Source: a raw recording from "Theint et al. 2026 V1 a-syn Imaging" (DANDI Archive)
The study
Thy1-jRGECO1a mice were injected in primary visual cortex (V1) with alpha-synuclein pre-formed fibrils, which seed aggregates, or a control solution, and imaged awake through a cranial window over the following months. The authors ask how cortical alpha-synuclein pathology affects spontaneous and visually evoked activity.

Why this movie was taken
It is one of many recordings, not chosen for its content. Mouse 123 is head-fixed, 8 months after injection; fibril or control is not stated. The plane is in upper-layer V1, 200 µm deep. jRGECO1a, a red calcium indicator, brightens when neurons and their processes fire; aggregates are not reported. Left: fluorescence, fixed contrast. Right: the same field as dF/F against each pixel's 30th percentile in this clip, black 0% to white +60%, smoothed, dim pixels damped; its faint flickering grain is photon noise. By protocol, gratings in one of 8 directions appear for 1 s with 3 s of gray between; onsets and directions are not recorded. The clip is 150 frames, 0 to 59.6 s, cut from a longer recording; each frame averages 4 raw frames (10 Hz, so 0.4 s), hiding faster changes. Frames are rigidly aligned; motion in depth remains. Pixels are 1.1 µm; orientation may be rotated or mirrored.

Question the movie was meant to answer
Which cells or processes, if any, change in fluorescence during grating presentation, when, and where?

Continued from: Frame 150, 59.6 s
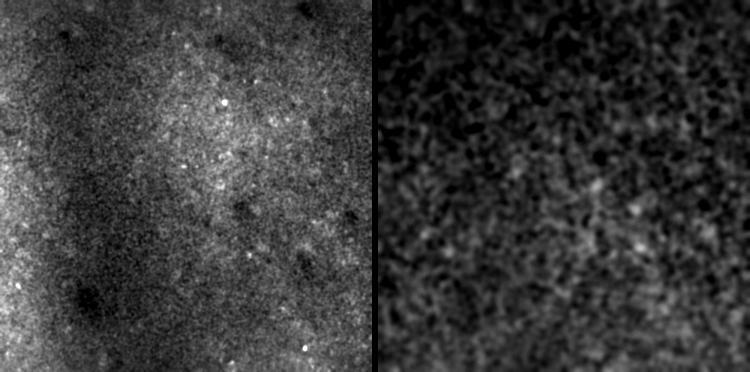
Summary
Upper-layer V1 neurons admit calcium when they spike, which brightens jRGECO1a until pumps and exchangers clear the ion. Here most resting fluorescence came from neuropil, and few cell bodies were recognisable.

The neuropil swung together across the field between broad elevation (15.2, 25.2, 40.8, 54.8, 56.8 s; up to 21% above baseline) and near-baseline (14.0, 26.4, 42.0, 55.6, 58.0 s). Part of this followed a 4.0 s cycle: the average cycle ranged from about 9% above baseline to slightly below it, with other swings on top. Calcium in the neuropil is the likely source. Tissue around an unlabelled vessel-like patch brightened by 18% while the patch rose only 4%, and most steady puncta and dark patches kept their contrast. Falls within 0.4 s suit Thy1-jRGECO1a, whose V1 signals halve in 110 to 180 ms [PMC6181368]. Small depth shifts probably remain.

Small structures, perhaps somata or cut dendrites, also brightened for 0.4 to 1.2 s, several repeatedly at the same place (20.4 and 51.2 s; 50.4, 54.8 and 58.8 s; 0.0, 4.8 and 34.4 s). The clip ended as the neuropil rose again.

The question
This movie answers the question only in part. Neuropil across the whole field changed with the period of the grating trials: 4.0 s was the best-fitting period, explained about a quarter of the variance, and in all 15 cycles counted from the clip's start the first 1.6 s was brighter than the next 1.2 s. The rhythm also appears in three other 8-month grating recordings, most clearly at this depth in another mouse, but not in a black-screen recording or in this mouse at 7 months. Neuropil responses to gratings are known in mouse V1 [PMC5519560]. Because onsets are not recorded, which part of the cycle held the grating is unknown, and trial-linked movement or arousal could contribute. Rises only about 2 s apart (54.8 and 56.8 s) show that other input is mixed in. A few compact sites shared the rhythm, but no single cell or process can be called grating-responsive, directions are unknown, and nothing bears on an alpha-synuclein effect.

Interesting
1. A few puncta stayed bright throughout while the neuropil around them rose by about 20%. They may be lysosomal indicator deposits, known for jRGECO1a [PMC4846379] and in Thy1 lines [PMC6181368], or lipofuscin. The persistence is clear but the identity is a guess. Test it with autofluorescence spectra, LAMP1 staining and, separately, phosphorylated alpha-synuclein staining.

2. A central punctum and a site lower in the field brightened with the 4 s cycle, peaking roughly 0.4 to 1.2 s after the average neuropil peak. They could be visually driven processes, or structures carried through focus by a small trial-linked movement. Confidence is moderate for the timing and low for the cause. Test it with fast volumetric imaging, a calcium-insensitive structural label and logged onsets.

3. A low structure flared at 50.4, 54.8 and 58.8 s, beside a steady punctum. Three events at nearly 4 s spacing suggest stimulus-linked firing, but it was not active on earlier cycles at that strength, so a preferred direction, a slow depth drift or chance are all possible. Confidence is low to moderate. Test it with grating directions, running and pupil measurements.

